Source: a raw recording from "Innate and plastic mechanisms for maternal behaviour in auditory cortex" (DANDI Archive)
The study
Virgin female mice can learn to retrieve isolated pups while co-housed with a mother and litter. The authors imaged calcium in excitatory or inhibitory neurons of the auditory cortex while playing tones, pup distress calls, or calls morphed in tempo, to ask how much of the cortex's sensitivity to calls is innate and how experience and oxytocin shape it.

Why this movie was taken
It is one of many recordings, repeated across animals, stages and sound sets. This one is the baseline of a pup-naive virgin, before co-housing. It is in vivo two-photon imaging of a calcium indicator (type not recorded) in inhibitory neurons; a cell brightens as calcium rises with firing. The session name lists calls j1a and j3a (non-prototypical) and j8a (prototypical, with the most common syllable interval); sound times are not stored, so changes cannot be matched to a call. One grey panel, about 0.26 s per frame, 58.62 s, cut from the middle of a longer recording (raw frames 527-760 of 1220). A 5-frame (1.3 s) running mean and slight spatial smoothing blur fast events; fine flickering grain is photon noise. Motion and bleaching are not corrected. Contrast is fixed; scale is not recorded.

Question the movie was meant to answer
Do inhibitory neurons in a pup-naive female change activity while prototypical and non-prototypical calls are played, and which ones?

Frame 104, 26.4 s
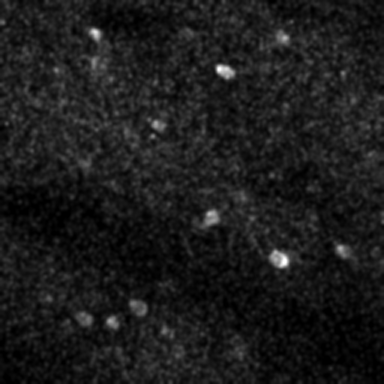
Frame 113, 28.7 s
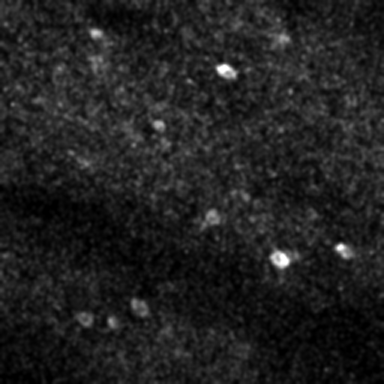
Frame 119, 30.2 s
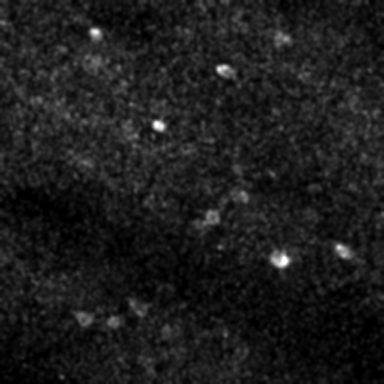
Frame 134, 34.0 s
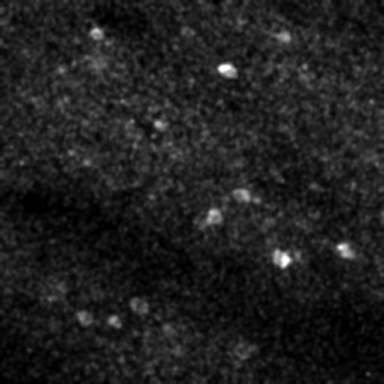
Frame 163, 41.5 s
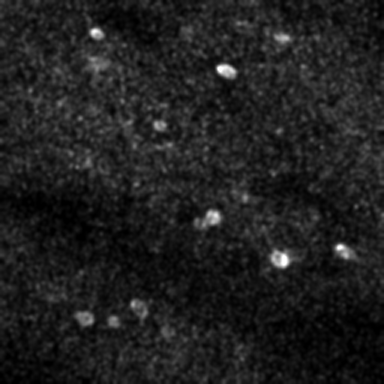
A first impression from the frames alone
Fixed dendrite-like spots act as a depth gauge, and the compact soma still changes strongly when they are in view. Seen: the same fine spots return at fixed positions below the compact soma. The pair shows at 25.1, 36.6 and 41.5 s; the left spot also shows at 28.4, 28.7, 29.9, 30.2, 35.1 and 38.4 s. With the left spot visible throughout, the soma is dim at 28.4-28.7 s and very bright at 29.9-30.2 s. With the pair in view it is bright at 25.1 s, almost lost at 36.6 s and intermediate at 41.5 s. Inference: similar spots mean a similar plane, so much of the soma change is probably calcium, not depth. The notes used these spots only as evidence of movement. Caveats: the spots are faint, may brighten with calcium themselves, and the 1.3 s running mean blends neighbouring frames.

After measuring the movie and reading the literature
Soma brightens with nearby spots equally bright
In the one inhibitory neuron examined, brightness changes several-fold in both recordings of its field even when two tiny neighbouring spots look equally bright; this points to calcium rather than focus as the main cause, but the spots themselves follow overall tissue brightness and are not a validated depth gauge.

No z-stack, second colour or unaveraged frames exist here, so depth was never measured. What follows separates what is seen from what is inferred, for one cell in two recordings.

The first reader proposed that two faint spots near a compact inhibitory neuron tell whether the focal plane has moved. The spots are real: both stand far above random background positions (about 131 raw units against 4 +/- 17) and recur in a second recording of the same field.

The cell changes strongly while the spots look alike. With both bright, it spans 234-781 raw units against 196-908 overall; in the second recording, 206-1015. Independent five-frame bins agree, as does matching on a field-wide index built from the other recording: 235-794 and 244-1015. All these gauges together explain 12% and 20% of the cell's variance. One detail needs correcting: between 28.7 and 30.2 s the right spot fades from 249 to 86.

Calcium is therefore the likeliest main cause, by inference. The cell also follows mean tissue brightness (r=0.59 and 0.40), so part of its change is shared.

The gauge itself is not validated. The spots follow tissue brightness measured far away (r=0.48-0.53). If focus shifts produced most of their change, other fine structures should dim as these brighten. Strongly opposed pairs among 124 puncta are 0.0-0.1%; an injected two-signed signal of the spots' size gives 23-30%, and simulated shifts of 0.6 axial widths or more give 7-11%. On bright structure, places chosen as dimming with the spots did not dim in the other recording, while brightening places did. Puncta in one other field and one other mouse also rarely oppose one another.

Several results point the other way. Shifts of 0.3 axial widths escape these tests. A spatial pattern tied to the spots survives removal of tissue brightness (map r 0.14), with slight replicated dimming in one of the two filters used. A third spot opposes the pattern in the main movie (r=-0.40) but not in the second (-0.09). The soma image widens when bright in the second recording. Puncta elsewhere predict the soma weakly in one direction (0.39). The near-5 s rhythm of the cell in this movie nearly vanishes in the second (26% against 4%). Some axial movement therefore remains possible, and the running mean could hide fast jitter.

The nearest paper opened, Ryan et al. (PMC7318612), already states that fine structures suffer from axial shifts more than somata and that depth needs an activity-independent marker. The source paper could not be opened. What remains is a useful check on one cell, not new biology.

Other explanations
1. Spots are a passive depth gauge, matched spots mean matched plane (about 0.2). For: L-R residual r 0.48 and 0.41; a residual pattern agrees between recordings (map r 0.14, null at most 0.04); M opposition in one recording. Against: dominated by one-signed covariation with neuropil; opposing puncta nearly absent; equal brightness can occur on either side of focus (inference).
2. Soma change is mostly depth (about 0.05). Against: matched range in 2 of 2 recordings; all gauges together explain 12% and 20%. For: width change 4.22 to 4.48 px in the second recording; gauges are themselves unvalidated, so a poor gauge would also explain little.
3. Soma and neuropil changes share a field-wide non-calcium brightness change such as movement or excitation power (about 0.07). Against: neuropil CV is only 5% against a 4-fold soma range, and neuropil leaves most soma variance. Not excluded for the small part.
4. L and R are branches of this soma sharing its calcium (about 0.05). Against: soma-spot correlation given neuropil is not significant in either recording.
5. L and R belong to another neurite or share an input (about 0.3; compatible with the best explanation). For: residual L-R correlation. Not traced.
6. Photon noise (<0.01): excluded by null positions and the second recording.
PROCESSING: could the running mean, smoothing or excerpt have made it? The 5-frame mean cannot make fixed spots in two recordings, and frames 112 and 118 share no raw frames; independent bins keep the result. It does blend fast axial jitter, which could make spots look equally bright while depth changed within 1.3 s: untested. The clip is the middle 234 of 1220 raw frames. Saturation (5-112 pixels per sampled frame) would only compress the soma range.

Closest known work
Nearest opened: PMC7318612 (Ryan et al. 2020, passages read). Same: axial shifts change structures smaller than the axial point-spread function, while about 10 um somata change relatively little; depth must come from a marker unaffected by activity. They used dye-filled vessels and found cytoplasmic tdTomato a weak depth marker. Differs: visual-cortex VIP boutons, reference volume, second channel. What is left as new: only the measurement for this one cell; the principle and the weakness of an activity-reporting gauge are already known.
PMC8387235 (passages opened): pup-call photometry and unit recordings from the same field of study; cites the source paper; nothing on depth in the passages read.
PMC7815594 (not opened, abstract): negative deviations in calcium imaging, loosely related.
Searches for neurites as depth reference found nothing nearer.

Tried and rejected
Depth axis from principal components: PC1 maps agreed (|r| 0.31) and tracked L and R but also neuropil (0.60, 0.75); cleaned of mean image and in-plane gradients, agreement fell to 0.15 and the soma correlation changed sign, so not a depth measure.
My first depth control injected only a two-signed mode. Because puncta are picked from the mean image, axial motion could dim most together, so I simulated that selection; opposing pairs still appear at shifts of 0.6 axial widths or more, not at 0.3.
Replicating dimming loci seen first (-1.6, -1.8; null sd 0.6) disappeared when limited to real structure, so with surround subtraction they were probably surround effects; a weaker signal stayed without surround subtraction after neuropil removal.
Ridge from puncta across recordings: L 0.52-0.55, R 0.59-0.61, soma 0.11 and 0.39, M about 0. The 0.39 weakens full independence of the soma.
Lateral drift as cause: rejected. Lag of soma against spots: peak near zero, uninformative after the running mean.

